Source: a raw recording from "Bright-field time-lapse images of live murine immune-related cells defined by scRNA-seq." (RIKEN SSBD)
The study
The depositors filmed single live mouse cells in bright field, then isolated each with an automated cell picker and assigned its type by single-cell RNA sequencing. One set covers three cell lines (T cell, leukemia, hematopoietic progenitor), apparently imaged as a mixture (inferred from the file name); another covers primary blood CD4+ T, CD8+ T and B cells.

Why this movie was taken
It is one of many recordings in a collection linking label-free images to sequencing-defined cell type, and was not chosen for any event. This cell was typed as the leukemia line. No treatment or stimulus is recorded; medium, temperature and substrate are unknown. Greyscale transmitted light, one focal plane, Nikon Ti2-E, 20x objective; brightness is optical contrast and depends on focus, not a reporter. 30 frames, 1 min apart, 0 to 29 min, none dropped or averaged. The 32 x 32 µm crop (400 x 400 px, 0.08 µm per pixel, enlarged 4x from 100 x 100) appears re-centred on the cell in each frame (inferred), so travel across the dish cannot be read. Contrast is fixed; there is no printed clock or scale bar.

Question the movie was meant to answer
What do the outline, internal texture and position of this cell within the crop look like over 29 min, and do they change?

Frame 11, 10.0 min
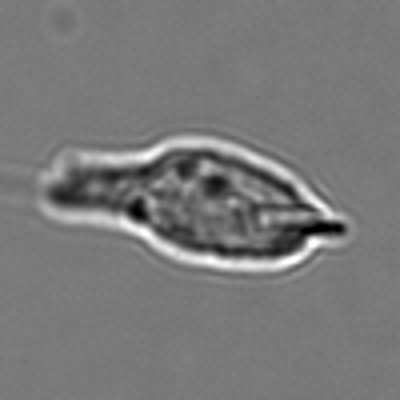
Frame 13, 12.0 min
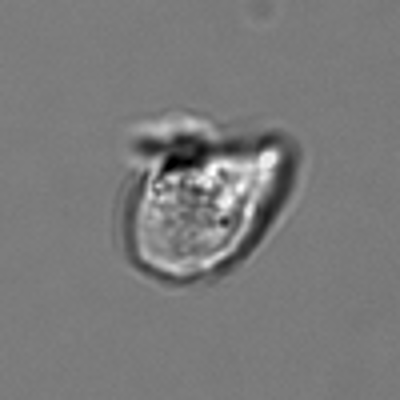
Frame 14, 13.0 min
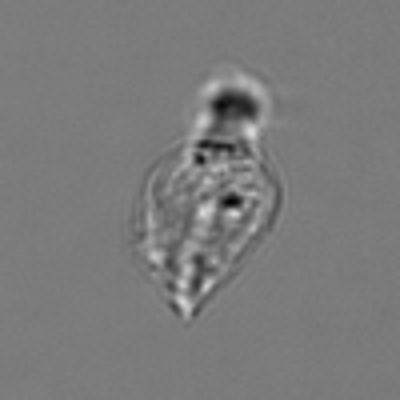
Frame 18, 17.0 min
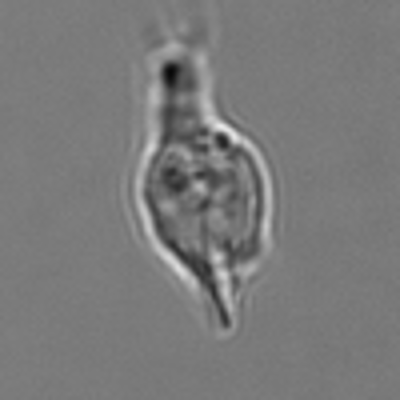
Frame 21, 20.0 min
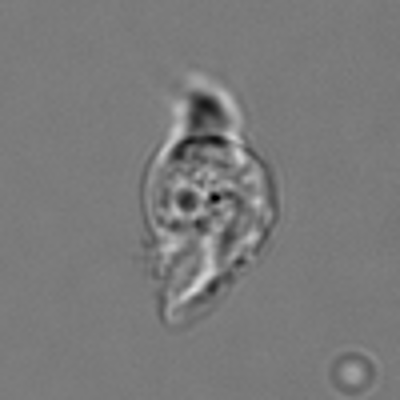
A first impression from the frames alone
Both runs end in a backward jump that returns the stalk's end to a place it held minutes earlier. Measured against the background, the cell runs front-first. It then appears about 32 µm back along its path at 12 min and about 25 µm back at 20 min. Each time the stalk's end lies within about 1-3 µm of an earlier rear position (9 vs 13 min; 17 vs 20 min). A tail trails out of the crop just before each jump (11, 19 min). Inference: an elastic rear tether fixed at one spot recoils when the front lets go, so a fast run would store its own reversal. Alternatives are a tracker switch to a second cell on the same path (perhaps one joined by the tail), or a shift of stage or camera frame. The last matters because background texture fixed to the camera would give the same reading as texture fixed to the dish.

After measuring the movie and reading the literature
Tailed leukemia cell twice jumps back along its path
In one movie, a crawling mouse leukemia cell with a trailing tail was found 23 to 33 micrometres straight back along its track twice, possibly because its front let go and the tail pulled it back, though a mix-up with another cell could not be ruled out.

The tests that would settle the cause (the uncropped field, faster imaging, cutting the tail) cannot be run on these files. What follows is two events in one cell.

A cell that crawls with a sticky rear must let go behind as fast as it advances. If it does not, the rear is drawn into a tail that pulls back. This leukemia cell may have lost that contest twice.

The crop follows the cell, so its path was rebuilt from the background; 212 of 213 usable frame pairs agree within 1.25 px. The cell travelled about 100 µm to the right in bursts of up to 19.6 µm per minute, its knobbed stalk behind. Between 11 and 12 min the body appeared 32.5 µm back. It turned, ran downward, and between 19 and 20 min appeared 23.0 µm back. In 2 of 2 jumps the displacement was almost exactly opposite to the way the cell pointed (cosine -0.99), and the knob did not change ends.

After each landing the body's bright rim is lost or inverted, in 6 frames of 30, while the knob stays dark. This could mean that the body came off the dish. Two things weaken that: after the second jump full inversion came a minute late, and another cell of this line has an inverted rim for most of its movie without jumping.

Could the processing have made the jumps? Yes, in principle. The crop hides the place the cell left, so a tracker switch to a following cell is not excluded. No tail is left in the vacated strips, which argues only against two cells still visibly joined. The background is probably camera-fixed, so it cannot exclude a stage shift. A debris spot argues against one for the first jump; the second has no such marker.

The more specific claim, a tether fixed at one spot that stores a position, is not supported. At landing the knob lies 3.7 and 2.3 µm from an earlier place, against medians of 3.2 and 2.0 µm for random points on its path. The tail already reached behind the landing place, the second return stopped about 15 µm short of that run's start, and two earlier pauses gave no recoil.

No similar jump occurs in 0 of 5 other movies, three of this line.

The record describes no behaviour, and no paper was found. Long tethered tails in leukocytes are known (nearest opened: PMC13694715), and so is forward recoil in fibroblasts. What would be new is whole-cell backward recoil along the tail; I did not find it in the passages read. Seen: two backward jumps. Untested: same cell, detachment and elastic pull.

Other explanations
(1) Tracker switch to another cell, about 22%. For: excerpting to a 32 µm crop hides the old body position after both jumps, so this could produce the jumps; 0 of 5 other movies show one; the direct 12->13 registration fails for lack of overlap. Against: the landing areas were occupied by the running cell 2-3 min earlier, so a follower would need about 20 µm in 3 min on the same line, twice (inferred); no tail remains after either jump, so not a visibly joined pair; same knob-and-body form. Total area drops 192 to 163 and 199 to 154 µm², which fits rounding or a different cell equally. An unlinked follower is not excluded.
(2) Flow or another cell pulling a tethered cell, about 8%: untestable without neighbours.
(3) Stage or camera shift, about 6%. The camera-fixed texture cannot exclude it. For jump 1 a debris spot keeps its place at 8, 9, 10 and 12 min within about 0.6 px in x and y; its scatter (0.25-0.28 px) exceeds that of injected spots (0.08 px), hinting it is in the sample, but the x excess rests on one frame. For jump 2 no marker exists, so the test cannot be run. A shift would not rotate the cell or change its rim.
(4) Active crawling backward, about 4%: speed and unchanged knob argue against.

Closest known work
Nearest opened: PMC13694715 (passages): GPR84-null neutrophils and Tre1-null hemocytes with long uropod tails (>50 µm in some neutrophils) tethered to the vessel wall. Same: long unreleased rear. Different: no backward jump in the passages read, mutant cells in tissue. It cites Worthylake 2001 (RhoA block, long monocyte tails), not opened.
PMC6414652 (opened passages): stretch and sudden recoil in fibroblasts, but forward after the rear fails, energy in matrix fibres.
PMC3808352 (opened passages): FLNa-null neutrophils do not retract uropods; it describes an anchored, elongating tail in MLCK-inhibited neutrophils; no recoil in passages read.
PMC9630475 (opened passages): infected neutrophils with long uropods and retraction fibres; no recoil in passages read.
PMC10431918 (opened passages): CD31-null neutrophils stretched, long uropods; none.
PMC3428288 (opened passages): T cell migration, uropod attachment and release; none.
PMC2684528 and PMC3656870 (abstracts only): weak front adhesion; anchored membrane tethers.
Left as new, if real: backward displacement of a whole leukocyte-like cell along its tail.

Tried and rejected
Direct 12->13 registration has no reliable peak, and the direct 20->21 peak is weak; positions come from indirect pairs. One of 213 pairs (7->11) was rejected as inconsistent. Return to a stored place: tested against a path-based null, at chance level. Tether root at the landing place: not found. The spot at 20 min as a marker for jump 2: seen in no other frame covering its place, so probably floating (with crop positions). A partner still joined by a tail: not seen in the vacated strips; signal in the second strip at 28-29 min was not resolved and is probably the cell's own front. Body area was not used as proof of identity. Rim inversion as a specific sign of detachment: weakened, since another leukemia movie shows a negative rim without jumps.

